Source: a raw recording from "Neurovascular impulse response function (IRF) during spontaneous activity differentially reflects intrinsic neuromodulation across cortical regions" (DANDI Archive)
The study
The authors image the dorsal cortex of awake, head-fixed mice to test whether the coupling between spontaneous neuronal activity and haemodynamics depends on neuromodulators. Other recordings include a mutant control sensor and noradrenergic receptor blockade.

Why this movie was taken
It is one of many resting-state recordings and was not chosen for what it shows. A female Thy1-jRGECO1a mouse with an implanted cannula is seen through a window over one hemisphere, anterior up; no stimulus. Left: neuronal calcium (jRGECO1a). Middle: norepinephrine (GRAB-NE). Right: total haemoglobin (blood volume) from reflectance. Brighter means above that pixel's clip median, darker below. The 54 s clip has 181 frames, 0.3 s apart; in the middle and right panels every other frame is interpolated. Fluorescence was corrected for haemoglobin absorption, but vessel artefacts can remain; motion and bleaching were not corrected. Single cells are not resolved; scale not recorded. Separate arousal records: body movement is highest at 12-16 s and 30-32 s; pupil diameter is largest at 14-16 s, with a smaller early high at 0-4 s.

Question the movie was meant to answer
How do calcium, norepinephrine and blood volume vary over the cortex and in time during spontaneous activity, and how do they relate to each other and to arousal?

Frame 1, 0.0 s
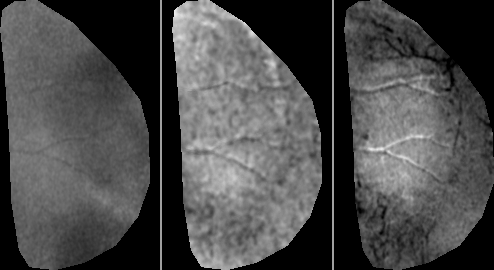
This is the dorsal cortex of one hemisphere, where three coupled players can be followed. Thy1-driven jRGECO1a reports calcium mainly in excitatory pyramidal neurons, pooled over many cells and their processes. GRAB-NE reports extracellular norepinephrine, which locus coeruleus axons release widely across cortex as arousal rises. Total haemoglobin reports blood volume, set largely by arterial tone. Active neurons and their neighbours normally signal arterioles to dilate, so volume follows activity by about a second or more, whereas norepinephrine can constrict vessels and also alters neuronal firing. The recording asks how these influences combine without a stimulus.

At this moment the neurons are near their median, slightly quieter in anterolateral and posterior patches, with no strong regional activation. Norepinephrine is patchy but mostly moderate, somewhat higher anteriorly and in a central-posterior area. Blood volume is clearly uneven: medial central cortex is relatively full, while anterior and posterior regions, with their pial branches, are below median. That mismatch with calcium may reflect activity before the clip. Pupil records place this in a modest early arousal high. The branching lines in the calcium and norepinephrine maps match surface vessels, so they are probably residual haemoglobin absorption, not local signalling.

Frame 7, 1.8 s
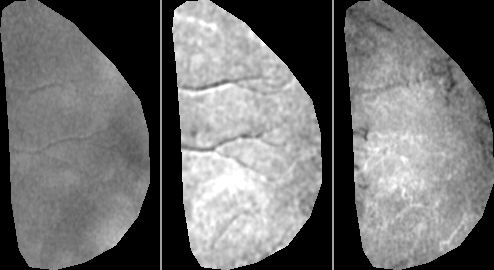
Pyramidal neurons fire in brief, regional bursts. A small posterolateral focus activates at 0.3 s and is fading by 0.6 s. Activity then rises across medial-posterior cortex, and at 1.2 s a much stronger burst fills the posterior-lateral margin, probably in visual areas. By 1.8 s calcium is back near its median, with only a weak remnant there. That rise and fall fits a short volley of synchronised spiking, blurred by indicator decay.

Blood volume ends higher over central and posterior cortex, but it is greatest medially rather than at the burst site, and 0.6 s is early for a full vascular response. Earlier activity, or a brain-wide influence, may contribute. Norepinephrine looks higher centrally and posteriorly, but its level swings between neighbouring samples, so a sustained release is not yet established. The vessel lines carry paired edges that reverse contrast, so slight brain movement, and not only residual absorption as I suggested earlier, probably contributes to them.

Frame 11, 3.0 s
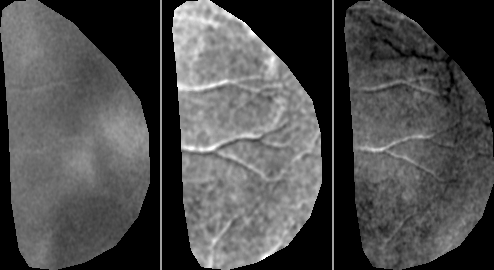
Pyramidal neurons produce another very local burst, followed by broader, weaker activity. At 2.4 s a compact posterolateral focus activates strongly, and by 2.7 s it is back below its median, so a small population probably fired together very briefly. Separately, a weak rise along the lateral margin lies anterolaterally at 2.1 s and farther back by 3.0 s, probably over somatosensory cortex, when a second patch appears more medially. This could be a travelling wave or successive activation of connected areas.

Blood volume falls almost everywhere, mostly between 2.4 and 3.0 s, including around the recent bursts. Arteriolar constriction could contribute, but so broad a fall is fast for smooth muscle, so movement or aliased pulse may add to it. The medial branches stay bright, partly through edge effects. The 2.4 s burst is too recent to judge its vascular response. GRAB-NE drops across the cortex between 1.8 and 2.4 s and stays lower at 3.0 s, just as the posterior excess goes. Norepinephrine may be clearing, but edges along the vessels at 2.4 s indicate movement, and a falling constrictor signal would not explain a falling volume.

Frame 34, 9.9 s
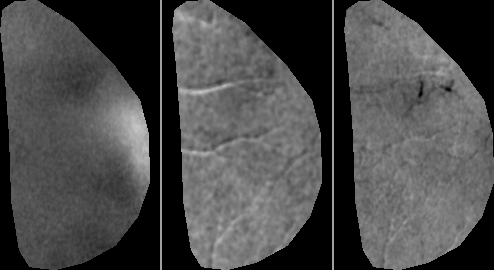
Neurovascular coupling shows its clearest candidate so far. Pyramidal neurons across medial-central cortex activate together at 4.2-4.5 s, during a moderate recorded movement bout at 4-6 s, and are weakly active by 5.4 s, when blood volume peaks over much of the same territory, including its pial branches. A lag of about a second fits arteriolar dilation driven by local activity, although volume was already slightly raised there at 4.2 s. The excess shrinks by 6.6 s and is gone by 8.7 s.

Calcium then turns lateral: an anterolateral burst at 6.6 s is followed by a compact posterolateral one at 7.2 s, broad quiet at 7.5 s, and paired anterolateral and posterolateral bursts at 7.8 s. New lateral activity from 8.7 s becomes strong at the lateral margin by 9.9 s, probably in somatosensory areas. Blood volume there is still near median, perhaps because too little time has passed.

GRAB-NE declines unevenly over these seconds, as pupil diameter also does, so norepinephrine may be falling with arousal. Its central-posterior patch at 4.2-5.4 s overlaps the volume rise, however, so imperfect haemoglobin correction probably shapes that local pattern.

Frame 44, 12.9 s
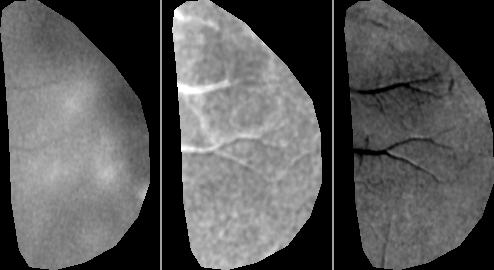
An arousal transition probably begins here. Until 12.3 s, pyramidal neurons continue their intermittent lateral bursts: activity at the lateral margin fades, with a small posterolateral focus at 10.5 s, returns at 10.8 s, and peaks strongly at 12.0 s alongside weaker anteromedial activity. By 12.9 s the pattern has switched, as medial and central cortex activate broadly with several brighter patches while the anterolateral margin falls quiet. This coincides with recorded body movement, so motor and sensory drive are likely contributors.

Lateral neurons do engage local neurovascular coupling, though modestly: at 10.8-11.4 s, about a second after the 9.9-10.2 s burst, lateral tissue holds about 0.6 µM more haemoglobin than the hemisphere as a whole.

At 12.9 s GRAB-NE is higher across most of the cortex, as expected if locus coeruleus axons release norepinephrine widely, although this sample is interpolated, so its onset is uncertain by about 0.3 s. Blood volume is lower, most sharply along straight branches running to the midline, probably draining veins. In other mice, locomotion first lowers haemoglobin in such veins (PMC11931294). Their opposite contrast in the GRAB-NE map suggests imperfect absorption correction.

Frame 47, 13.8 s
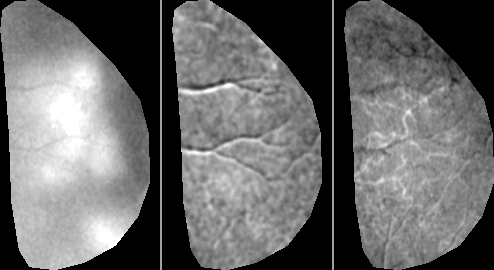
Pyramidal neurons now fire strongly during the recorded movement. Calcium rises about 8% across medial-central cortex by 13.2 s and stays high through 13.8 s, briefly breaking into patches, while a posterolateral margin focus, probably visual, builds and persists. The anterolateral margin stays relatively quiet.

Pial arteries probably begin to dilate: thin, winding vessels over central cortex fill by 13.8 s, about a second after activation began, without obvious paired motion edges. Surrounding tissue fills too, while less active anterior cortex stays low. This fits neurovascular coupling, though arousal-linked vasodilation is possible. The straight veins draining to the midline are darkest at 13.2 s and much less so by 13.8 s. They darken as single bands rather than paired edges, which favours a brief venous volume fall, as other mice show at locomotion onset (PMC11931294), over simple brain movement.

GRAB-NE rises in every region at 13.2 s, by about 0.8% laterally and 1.5% anteromedially, and is mostly lower again by 13.8 s. The breadth fits norepinephrine release, but the largest rise lies where haemoglobin is lowest and the fall is abrupt, so correction error or movement probably adds to it.

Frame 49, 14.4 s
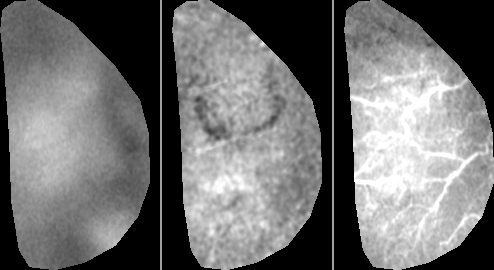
The pial arterial tree now dilates strongly, roughly 1.5 s after calcium began rising at 12.9 s. The winding vessels of 13.8 s fill into a connected network by 14.4 s: branches from the lateral margin, probably middle cerebral, run toward medial ones, probably anterior cerebral. Tissue fills most over medial-central cortex, where neurons had fired, while the anterior pole stays low. This supports neurovascular coupling. Arteries over the quieter lateral cortex also fill, however, so endothelium may be conducting dilation upstream, or arousal may be dilating the tree more generally. The midline-draining veins are no longer dark.

Pyramidal neurons stay strongly active centrally until 14.1 s, then calcium drops by more than a third, leaving a moderate medial-central signal and a posterolateral one. The activation is therefore easing, not over, as the vessels fill.

GRAB-NE is above its median in every region, near the pupil peak, which fits widespread release. Its central-posterior patch overlaps the filled tissue, so that local excess may be correction error. A new low arc, matching no clear vessel, is probably an artefact.

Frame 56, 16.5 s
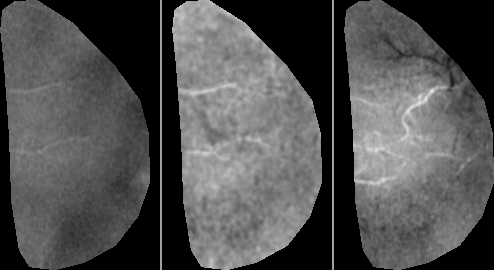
The movement-related activation continues and then ends, and the arterial dilation recedes more slowly. Medial-central calcium stays at about 6-8% from 14.7 to 15.6 s, collapses at 15.9 s and ends below median posterolaterally. Pyramidal neurons have thus been held active for about three seconds, as long as the mouse moved strongly, and the abrupt end suggests that motor, sensory or arousal drive was withdrawn.

Blood volume falls first posteriorly, where smaller arteries fade by 15.0 s. Central tissue and the winding, probably middle cerebral, branch stay fuller, matching the most active territory, and are still raised at 16.2 s. An anterolateral vessel turns dark at 16.5 s without clear paired edges while that artery remains filled. It did not fill with the arteries at 14.4 s, so it may be a vein losing volume; its exact onset is uncertain because this sample is interpolated.

GRAB-NE peaks across all regions at 15.0 s, within the pupil maximum, and stays raised until 16.2 s. Four successive high samples over both full and less full tissue fit sustained norepinephrine release better than correction error alone. Paired edges along veins at 15.6-16.2 s still indicate movement, so its size is uncertain. Arteries stay full meanwhile, so any norepinephrine-driven constriction is not dominant.

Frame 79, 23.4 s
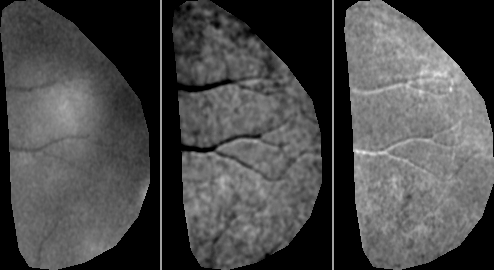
The cortex returns to a quieter, post-movement regime: the dilated arterial tree has relaxed, while pyramidal neurons resume brief regional bursts. A compact posterolateral focus fires intensely at 17.4 s, straight after a local lull, and is joined by lateral cortex at 17.7 s. Activity then appears anterolaterally at 18.9 s, spreads across lateral cortex at 19.5-19.8 s and subsides by 20.4 s. The same posterolateral focus fires intensely again at 21.6 s and is nearly gone by 21.9 s, before weaker activity at the lateral margin at 22.2 s and over medial-central cortex by 23.4 s. The repeated site suggests a local circuit.

The winding arteries have lost their excess volume by 17.4 s, and the dark anterolateral vessel has recovered by 18.0 s. At 18.6 s the posterolateral artery and lateral tissue fill, about a second after the 17.4-17.7 s bursts, which fits neurovascular coupling. The 21.6 s burst is not followed by such filling through 23.4 s. Blood volume also swings almost everywhere at once, so local calcium predicts only part of it. The midline veins become prominent, possibly with delayed venous filling.

GRAB-NE drifts lower, fitting norepinephrine clearance as the pupil narrows. The sharp final drop follows 22.2 s as haemoglobin rises, with opposite contrast in veins, so correction error probably exaggerates it.

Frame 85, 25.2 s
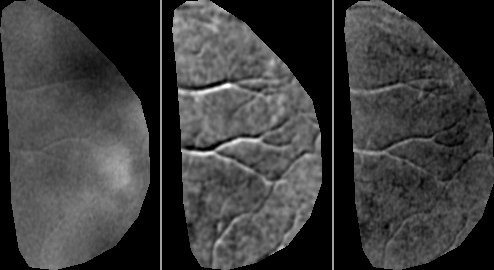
The pial arteries fill again, briefly and without recorded peak arousal. Winding branches, most clearly a posterolateral one that is probably middle cerebral, are faint at 23.4 s, fullest at 24.0 s, partly full at 24.6 s and no longer raised by 25.2 s, when volume is low almost everywhere. The lack of paired edges at the peak favours real arterial filling. The nearest strong local firing, the 21.6 s posterolateral burst, came 2.4 s earlier, longer than the roughly one-second lag of the movement response, and the 23.4 s medial-central burst only 0.6 s earlier. Because the whole hemisphere fills and empties together, vasomotion, a pressure change or aliased pulse is at least as likely as local neurovascular coupling.

Pyramidal neurons fall broadly quiet after 23.4 s, deepest laterally at 24.6 s, apart from a compact posterolateral burst at 24.3 s. Activity then appears anterolaterally and posteriorly at 24.9 s, and at the lateral margin and posterolaterally by 25.2 s, while anterolateral cortex is quiet.

GRAB-NE recovers anteriorly, but its posterior patch at 24.0 s overlaps the volume peak and paired vein edges at 25.2 s indicate movement, so release remains unproven.

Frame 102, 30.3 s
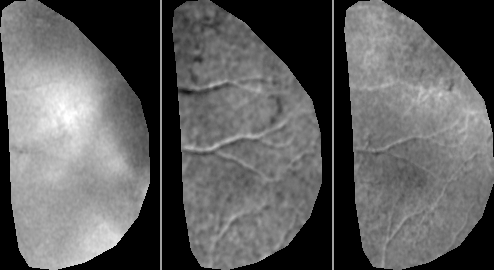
A second arousal-linked cortical activation probably begins here. Until 29.7 s, pyramidal neurons repeat their intermittent pattern: lateral, posterolateral and central patches at 26.1 s, a posterolateral-central patch at 26.7 s, broad quiet at 27.0 s, a strip along the lateral margin at 27.6 s that joins central activity as an oblique band by 28.5-28.8 s, quiet at 29.4 s, and a strong burst at the anterolateral margin at 29.7 s. By 30.3 s calcium surges across medial-central and posterior cortex, strongest centrally, while the anterolateral margin stays relatively low. It coincides with recorded movement and resembles the 12.9 s transition, suggesting a recurrent movement-related state.

Blood volume recovers by 26.1 s. The posterolateral, probably middle cerebral, artery and nearby tissue become modestly fuller at 26.4-27.0 s, after posterolateral activity at 25.2-26.1 s, which fits local neurovascular coupling. Volume then shifts anteriorly, leaving a central-posterior deficit. The surge is too new to explain this pattern.

GRAB-NE is low from 27.0 to 30.0 s apart from one higher sample at 28.2 s, while the pupil is at its narrowest so far; less norepinephrine release is plausible. It only partly recovers by 30.3 s, an interpolated sample with vein edges, so renewed release is not established.

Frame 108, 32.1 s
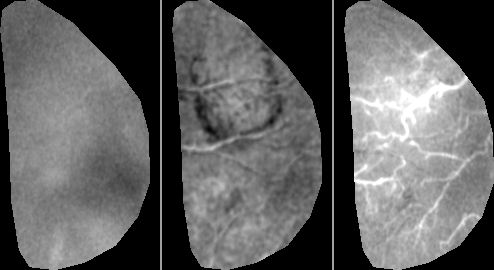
Neurovascular coupling repeats the strong response of the first movement episode. Pyramidal neurons surge about 8% across central cortex at 30.6 s, stay active through 31.8 s over a narrowing territory, then fade, dipping posterolaterally by 32.1 s. A winding artery beside the most active territory, probably middle cerebral, fills between 30.6 and 31.2 s. Filling then extends through medial and posterior branches and is strongest by 31.8 s, about 1.2 s after the calcium peak. Tissue fills most around this artery, favouring local coupling; dilation in less active posterior branches suggests conducted or arousal-linked vasodilation too.

The midline veins darken as the arteries begin to fill, by about 2.6 µM relative to nearby tissue at 31.2 s, and largely recover by 32.1 s, repeating the 13.2 s sequence. This supports a brief venous volume fall, possibly compression: in other mice, locomotion changes intracranial pressure and lowers haemoglobin in draining veins before the arteries fill, perhaps making room for them (PMC11931294).

GRAB-NE rises in every region at 31.2 s as the pupil widens slightly, fitting norepinephrine release, but falls by 31.8 s as haemoglobin rises, with mirrored veins, so correction error may shape both. The low arc recurs around the filled territory, suggesting a haemodynamic or movement artefact.

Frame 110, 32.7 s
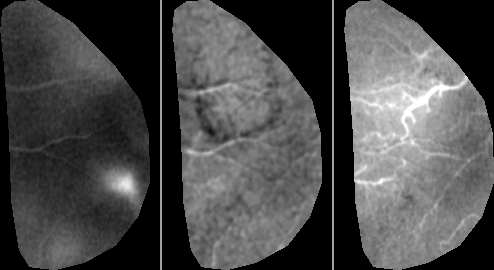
Pyramidal neurons enter a widespread quiet state as the recorded movement ends, yet a small posterolateral population fires strongly within it. That territory is the quietest at 32.4 s and holds the only intense burst at 32.7 s, while calcium drops below median across most of the rest. The focus lies close to the earlier posterolateral bursts, suggesting a recurrent local circuit, perhaps lateral visual or auditory cortex. Synchronised firing after a brief lull could be a local up-state or thalamic input; firing amid broad quiet argues against brain-wide arousal as its direct trigger.

Arterial dilation is receding unevenly: posterior branches and surrounding tissue lose volume, while the probable middle cerebral artery beside the earlier central surge stays filled. This persistence fits slow relaxation after local coupling. Because this haemoglobin sample is interpolated, the speed of the fall is uncertain, and the new burst is too recent to have caused a vascular response.

GRAB-NE shows no sustained rise. Its low arc weakens as the filling recedes, which supports a haemodynamic artefact.

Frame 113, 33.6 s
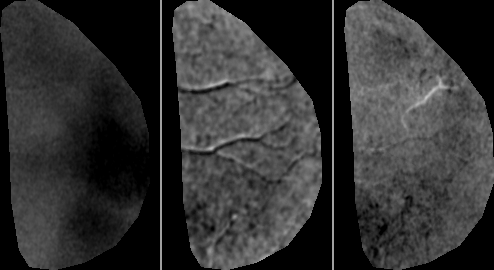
Lateral pyramidal neurons pass from synchronised firing into a deep quiet within 0.6 s. As the posterolateral focus collapses at 33.0 s, weaker activity appears along much of the lateral margin. Calcium then drops around the former focus by 33.3 s, and by 33.6 s the low zone covers most of lateral cortex, while medial cortex stays nearer its median. Spread from the burst site suggests a down-state, perhaps through local inhibition or withdrawn excitation; blood volume has no matching lateral dip, so faulty absorption correction is an unlikely cause.

The arterial tree continues to relax. Medial and posterior branches fade, posterior-medial tissue falls below median, and the probable middle cerebral artery narrows to a faint segment, still raised about 3 s after the 30.6 s surge. The 32.7 s burst has not filled nearby vessels, but only 0.9 s has passed.

GRAB-NE shows no clear release. Vein edges reverse polarity between 33.0 and 33.6 s, indicating back-and-forth brain movement, and the low arc disappears as the filling recedes.

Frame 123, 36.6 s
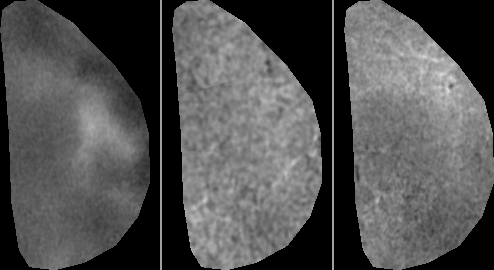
Lateral pyramidal neurons first sink deeper into the quiet state and only slowly leave it. At 33.9 s lateral calcium reaches its lowest yet, about 5% below median, while medial-central patches are active beside it. So the quiet is regional, which suggests a local down-state rather than a brain-wide fall in drive. Centrolateral calcium partly recovers by 34.2 s. At 34.5 s a small posterolateral focus fires beside a very quiet posterior patch, then fades, and the lateral margin stays low until about 35.7 s. Activity then covers anterolateral and central cortex, moves posterolaterally by 36.0 s as anterior cortex falls quiet, and remains a branching lateral band at 36.6 s. This could be a travelling wave or sequential recruitment of connected somatosensory areas.

The probable middle cerebral artery has largely relaxed by 35.1 s. Neither the 32.7 nor the 34.5 s focal burst clearly fills nearby vessels about 1.5-2 s later, so such small bursts do not reliably recruit them. Anterolateral vessels instead fill by 36.0 s and partly persist, too soon after the 35.7 s activation to credit it alone; vasomotion is possible.

GRAB-NE falls and recovers without a sustained trend. Its arc is raised at 34.2-34.8 s while haemoglobin is low, the mirror of its earlier darkening, so it remains a probable haemoglobin-correction artefact.

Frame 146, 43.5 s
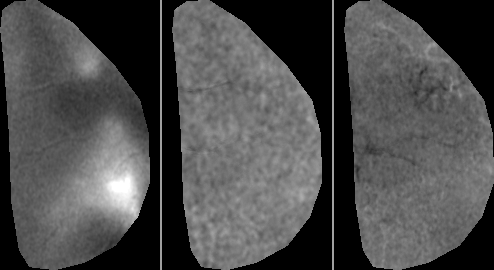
A movement-like cortical state recurs here in milder form. Pyramidal neurons across medial-central cortex surge from 36.9 s, peak near 5% at 37.2 s and fade by 38.4 s, with a brief return at 39.0 s while anterolateral cortex falls quiet. Recorded movement at 36-38 s is about three times its usual level, though below the two main bouts, so graded motor, sensory or arousal drive is likely.

The vessels repeat the earlier sequence: midline-draining veins darken at 37.2 s, with the calcium peak, and the winding arteries fill at 37.8 s. Filling is smaller and shorter than before, in line with weaker activity, and volume is low again by 39.0 s. This fits neurovascular coupling with an early venous volume fall. An anterolateral vessel, not clearly an artery, darkens at 40.8-41.4 s and recovers by 42.0 s.

Calcium then becomes focal: a small posterolateral burst at 40.5 s, brief medial-central activity at 41.7 s, an anterolateral focus at 42.3-42.9 s, and by 43.5 s an intense posterolateral burst that fans forward and medially, supporting a recurrent local circuit there.

GRAB-NE is raised broadly at 37.8 and 39.0 s but below median between them, and falls by 40.8 s. Release with movement is plausible, but strong paired vein edges and low haemoglobin at 39.0 s make movement or correction error contribute. The posterolateral burst is too recent to judge its vascular response.

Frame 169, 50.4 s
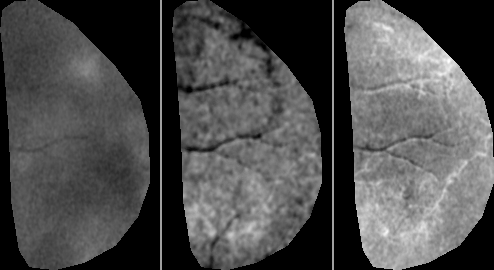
The cortex combines a local arterial response with a large volume swing that local firing does not explain. After the intense 43.5 s burst, posterolateral pyramidal neurons are quiet by 44.4 s, just as the neighbouring artery, probably middle cerebral, fills sharply; it stays full at 45.0 s and has relaxed by 45.9 s. A lag of about 0.9 s supports neurovascular coupling, although volume also rises widely. Calcium rises briefly over medial and lateral cortex at 45.3 and 46.5 s, during modest recorded movement, with lateral quiet between. Posterolateral neurons are then active from 48.0 s and burst intensely at 48.9 s, together with anterior cortex, and are silent by 49.2 s.

Blood volume plunges by 49.2 s across most of the cortex, including arteries and midline veins, then rebounds by 50.4 s as the posterolateral artery refills, about 1.5 s after the 48.9 s burst. The posterolateral tissue spared from the plunge overlaps the activity begun at 48.0 s, so local dilation may offset it. So fast and broad a swing suggests a pressure or movement effect more than arteriolar tone alone.

GRAB-NE mirrors haemoglobin in some large vessels and shows strong vessel edges at 49.2 s, indicating correction error and movement, while its posterior tissue falls and rises with volume. Norepinephrine release is therefore not established, and the plunge cannot be assigned to norepinephrine-driven constriction.

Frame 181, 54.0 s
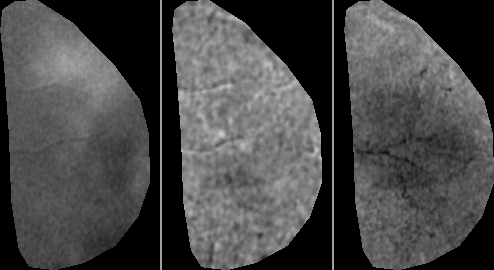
Posterolateral pyramidal neurons fire one of their strongest bursts, yet neurovascular coupling produces no clear arterial response before the clip ends. They flicker weakly at 51.0 s, dip below median at 51.3 s, fire intensely at 51.6 s with a weaker forward extension, and are back at median by 51.9 s, again suggesting a recurrent local circuit that is released from a brief lull. After quiet with weaker lateral activity at 52.5 and 53.1 s, calcium surges across anterolateral cortex at 53.4 s and narrows anteriorly by 54.0 s.

The posterolateral, probably middle cerebral, artery instead loses its earlier filling by 51.6 s and stays unfilled 2.4 s after the burst. Central volume falls and remains low to the end, with dark midline-draining veins, so a wider volume decrease may mask or oppose local dilation. Anterior cortex is relatively fuller already at 52.8 s, before its surge, so that firing cannot explain it.

GRAB-NE swings broadly between samples without a trend. Its low central-posterior patch follows low haemoglobin at 51.6 and 53.4 s, possibly from overcorrection. Norepinephrine-driven constriction remains unproven; a single focal burst predicts arterial volume inconsistently.

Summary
Cortical pyramidal neurons, blood vessels and norepinephrine interact on different timescales. Away from movement, neurons fired in regional bursts lasting roughly a second or less, along the lateral margin and at one posterolateral site (strong at 2.4, 7.8, 17.4, 21.6, 32.7, 43.5, 48.9 and 51.6 s). During movement they instead activated medial-central cortex, for about three seconds from 12.9 s, under two seconds from 30.3 s, and more weakly near 4.5 and 37.2 s, while the anterolateral margin stayed quieter. The pial arterial tree then filled, strongly by 14.4 and 31.8 s and weakly by 37.8 s, about 0.6-1.5 s after calcium rose or peaked. One probable middle cerebral branch was still raised at 33.6 s, when lateral neurons were deeply quiet. This fits neurovascular coupling, probably strengthened by conducted or arousal-linked dilation. Blood volume also swung across the whole hemisphere, as in the 49.2 s plunge, without matching calcium. GRAB-NE was raised over all regions at the pupil maximum (14.4-16.2 s), consistent with norepinephrine release, but haemoglobin and movement shaped much of its local pattern.

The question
The movie answers this partly. Medial-central calcium follows arousal as movement: over 2 s bins it correlates with body movement at r = 0.90. Each region's calcium, relative to the hemisphere, predicts its own blood volume 0.6-1.2 s later (r about 0.6-0.75 in lateral, posterolateral and medial-central cortex). Outside the two main movement episodes this holds laterally and posterolaterally (about 0.6) and is marginal medially (0.5). Hemisphere-wide volume swings then show no relation to mean calcium, and compact posterolateral bursts do not reliably fill the adjacent artery (filled after 43.5, not 51.6 s). GRAB-NE outside vessels follows pupil diameter (r = 0.88; 0.78 after removing slow drift) but hardly follows mean blood volume (r = 0.14). In other work, rapid pupil dilations accompany noradrenergic axon activity (PMC5105162). Release with arousal is therefore likely, yet not proven: a mutant sensor in another mouse also fluctuates, about half as much and weakly with pupil and movement. An effect of norepinephrine on vascular tone is not visible here, and one clip cannot establish causality. In a recording of this mouse under noradrenergic receptor blockade, arteries still filled with a large activation, so the dilation does not depend wholly on those receptors.

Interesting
1. Posterolateral neurons repeatedly fire compact bursts at the same place, several times just after a local lull (17.4, 32.7, 51.6 s). After the 32.7 s burst, quiet spreads over lateral cortex and deepens until 33.9 s while medial patches stay active. This could be a recurrent circuit with local up- and down-states. I am confident of the recurrence, less of the mechanism. Laminar electrophysiology with sensory mapping, and silencing of thalamus or local interneurons, would test it.

2. Midline-draining veins lose volume at three movement bouts (13.2, 31.2 and 37.2 s), as or just before arteries fill. Similar darkening occurs in two other recordings of this mouse, one under noradrenergic blockade, and other mice show it at locomotion onset (PMC11931294). Raised intracranial pressure may briefly compress the veins, or their emptying may make room for arterial filling. Confidence is moderate for the volume fall, low for its cause, because brain movement adds to it. Two-photon vessel diameters with simultaneous pressure recording and motion tracking would test it.

3. Local neurovascular coupling seems to run beneath a separate, hemisphere-wide volume rhythm. Regional volume follows regional firing by about a second, yet the shared swings, about 2-3 s apart at 18-25 s, follow neither calcium nor GRAB-NE. Vasomotion, blood pressure, breathing or aliased pulse could drive them. I am fairly sure of the separation, unsure of the driver. Faster imaging with heart rate, respiration and blood pressure recorded would test it.

